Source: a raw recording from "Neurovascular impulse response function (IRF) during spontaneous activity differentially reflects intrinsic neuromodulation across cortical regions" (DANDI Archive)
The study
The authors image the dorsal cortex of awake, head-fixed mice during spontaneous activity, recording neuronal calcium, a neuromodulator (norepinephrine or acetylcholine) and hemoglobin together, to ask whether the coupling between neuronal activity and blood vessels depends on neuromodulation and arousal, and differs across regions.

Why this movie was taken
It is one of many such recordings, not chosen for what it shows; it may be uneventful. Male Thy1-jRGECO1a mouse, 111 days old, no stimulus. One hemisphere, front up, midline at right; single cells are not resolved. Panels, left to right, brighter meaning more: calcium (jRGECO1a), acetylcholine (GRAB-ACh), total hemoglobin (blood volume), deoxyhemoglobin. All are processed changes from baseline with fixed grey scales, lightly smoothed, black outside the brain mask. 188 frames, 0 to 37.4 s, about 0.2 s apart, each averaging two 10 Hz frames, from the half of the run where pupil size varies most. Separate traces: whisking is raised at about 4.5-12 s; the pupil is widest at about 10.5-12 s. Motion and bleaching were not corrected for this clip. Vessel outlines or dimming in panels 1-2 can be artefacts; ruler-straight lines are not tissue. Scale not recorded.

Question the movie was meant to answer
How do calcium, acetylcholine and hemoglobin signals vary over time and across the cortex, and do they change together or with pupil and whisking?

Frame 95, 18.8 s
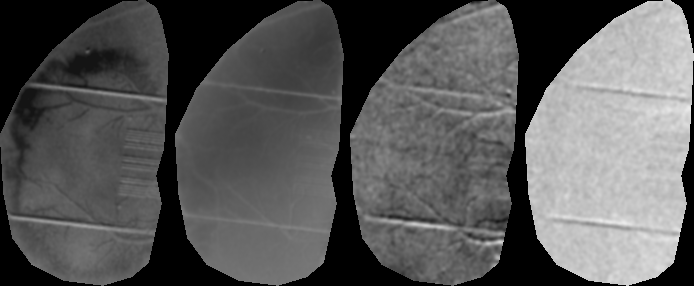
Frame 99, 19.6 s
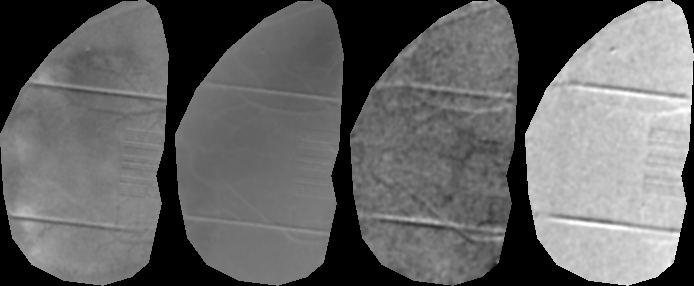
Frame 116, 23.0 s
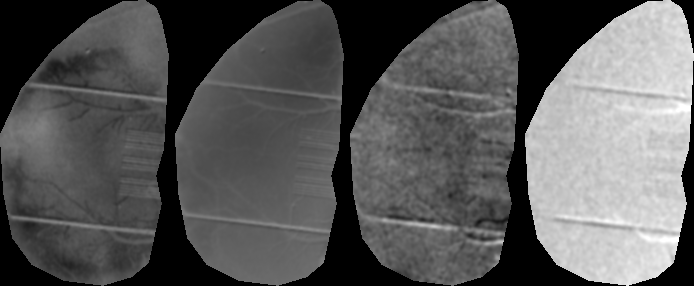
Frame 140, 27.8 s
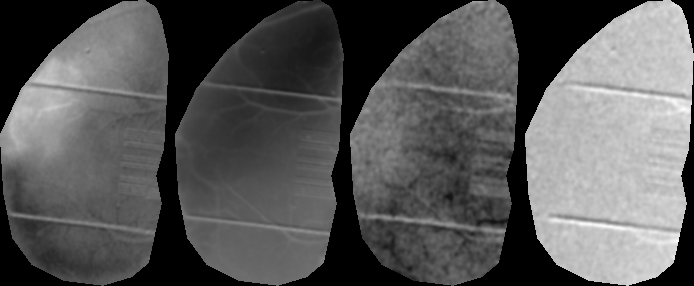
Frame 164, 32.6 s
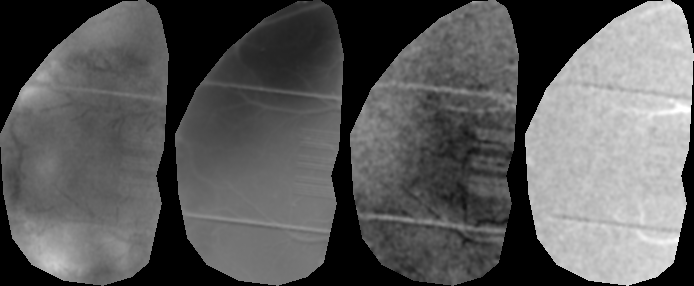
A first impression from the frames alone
A repeated motif: frontolateral burst, then frontal silence with lateral-central firing about 1 s later. The same sequence appears at 19.2 to 20.2 s, 23.4 to 24.4 s and 29.8 to 30.8 s. Frontolateral neurons fire while the adjoining lateral margin is dark; about 1 s later the frontal arc is near the display floor and lateral or lateral-central cortex is bright. The notes describe each episode separately as local up and down states, but repeating with the same layout and delay suggests a stereotyped circuit sequence. Possibilities are a travelling up state between frontal motor and somatosensory cortex, or a small repeated orofacial act such as swallowing or jaw movement that a whisking trace would miss (both inference). At 27.6 to 27.8 s activity passes to lateral cortex faster, so the motif is not invariant.

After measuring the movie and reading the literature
Quiet-state cortical flicker without a fixed one-second sequence
When this mouse went still, patches at the front and side of its cortex switched on and off within fractions of a second, but the claimed one-second sequence from front to side fits only one of its three examples once every frame is viewed.

The tests that would settle this claim could not be run: full-rate calcium over all quiet periods, jaw video, EMG and LFP are not in the clip. Those that could be run do not support a 1 s sequence.

Seen: after whisking ends near 12 s, smooth activity gives way to patchy switching. Frontal and lateral fields brighten and darken within one or two frames. Frontolateral frame-to-frame variability doubles and its correlation with the lateral margin falls from 0.70 to 0.35. The switching is unrelated to line contrast.

The claimed sequence, a frontolateral burst followed about 1 s later by frontal silence with lateral-central firing, fits 1 of 3 events. The start is present in 3 of 3 and the frontal floor at +1 s in 2 of 3. At 19.2 s the floor came before the burst. At 23.4 s lateral-central cortex is only faintly brighter at +1 s. At 29.8 s it lights at +0.2 s, frontal cortex fires again at +0.4 s, then goes silent, and lateral-central cortex is bright again at +1.0 s. The +1 s maps correlate -0.17, 0.17 and 0.77. One of 16 frontolateral peaks is followed by the strict end state at exactly +1.0 s. None of five other movies shows the order convincingly, though three offer almost no start states.

Against this reading: the last two events do look alike at +1 s, and forward order exceeds backward 8 to 2 within 2 s (p=0.057 and 0.087). With looser definitions this is 13 to 13. A post-hoc excess at 2.0 s exists.

Could excerpting have made it? The reader saw 30 of 122 quiet frames at a median step of 1.0 s, and the reported lag equals that step. Yet random 1 s grids never produced even two qualifying pairs, and the grid actually shown produced one. Sparse sampling alone therefore does not explain the report; lenient matching of unlike frames is also needed, which is inference. Averaging two 10 Hz frames hides any lag under 0.2 s, and the display floor clips the troughs.

The cause of the switching is untested. Smaller pupil goes with more of it in both clips of this mouse and in Thy1_207, but not in Thy1_211, and the reverse holds in Thy1_110. A low-arousal, local slow-wave account is plausible for this mouse only. Brief, prominent 23.4 and 29.8 s peaks mean that epileptiform discharge is unlikely but not excluded.

Nearest opened paper: PMC9722264, which says that local bursts and silences can occur in awake rest. Nothing new is established; a 0.2 s hand-off in two events is a lead.

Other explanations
1) Stereotyped 1 s frontal-to-lateral sequence: about 7%. For: 29.8 s event, partial likeness of 23.4 s, forward excess. Against: 1 of 3 events, no +1 s peak, 0 of 5 other movies. Needs full-rate, whole-run data, which I could not get.
2) Faster travelling event, FL to LC in about 0.2 s: about 10%. For: LC focus at 23.6 and 30.0 s; lead asymmetry 0.33, null SD 0.15 (18-31.5 s). Against: region and window chosen after looking; 0.15, SD 0.12, over the whole quiet period; -0.06, SD 0.08, in the same mouse's other run.
3) Epileptiform discharge, as in some GCaMP6 lines: about 5%. For: 29.8 s peak is the most prominent and brief (prominence 17.5%, width 0.31 s; 23.4 s: 11.5%, 0.27 s), in the antero-lateral region named by PMC5604087. Against: other prominences grade down (12.2, 10.2, 9.6, 8.2, 8.0%) with no separate cluster visible, and the events are not regularly spaced. Not excluded at 5 Hz in one hemisphere without LFP.
4) Orofacial act: under 5%. Whisking averages 0.03-0.05 (1.5 s bins) at the events. No jaw trace or EMG: untested.
5) Tissue motion or haemodynamic residue: under 5%. No line-contrast correlation, but contrast at 23.6 s is z +1.9, and arc haemoglobin falls from 0.91 to 0.26 uM in the 0.6 s before 29.8 s. Neither matches the one-frame calcium reversals of about 10%. Vessel outlines in panel 1 are artefacts; parenchyma reverses too.

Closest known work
Nearest: PMC9722264 (opened, passages). Same: bursts alternating with silence; says such activity can be local and can occur in awake rest. Differs: no frontolateral-to-lateral sequence at 1 s in the passages read. What is left as new: nothing established; only an untested 0.2 s hand-off.
PMC5401891 (opened, passages): conserved slow-wave motifs from anaesthesia towards waking; differs in voltage imaging and waves over at least half the cortex.
PMC5648115 (opened, passages): delta-band anterior-posterior lead-lag within about 0.06 s under anaesthesia, absent awake; lag far shorter than claimed here.
PMC5328594 (opened, passages): spontaneous mesoscale motifs in awake and anaesthetised mice; differs in being spike-triggered mapping.
PMC5604087 (opened, passages): interictal-like antero-lateral events in some GCaMP6 lines; used as a rival.
PMC12871110 (not opened; abstract): motif analysis of wide-field calcium.

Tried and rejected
For a +1 s lag: cross-correlation, FL-peak-triggered averages (23), state pairs with two nulls (13, 17), leave-one-out maps (14), template time courses (14), lead-lag asymmetry (23), forward-backward test (34). None gives significant support at +1 s.
For my own sampling account: random ~1 s grids and the actual shown grid (34) did not reproduce three apparent repeats, so I withdrew 'sampling artefact' as established.
For the low-arousal account: flicker against pupil, 5 clips with pupil (34), mixed sign.
Not possible here: full-rate and whole-run data, jaw or face video, EMG, EEG/LFP, second hemisphere.
Post-hoc 2.0 s excess (13) not pursued: few, clustered frames.

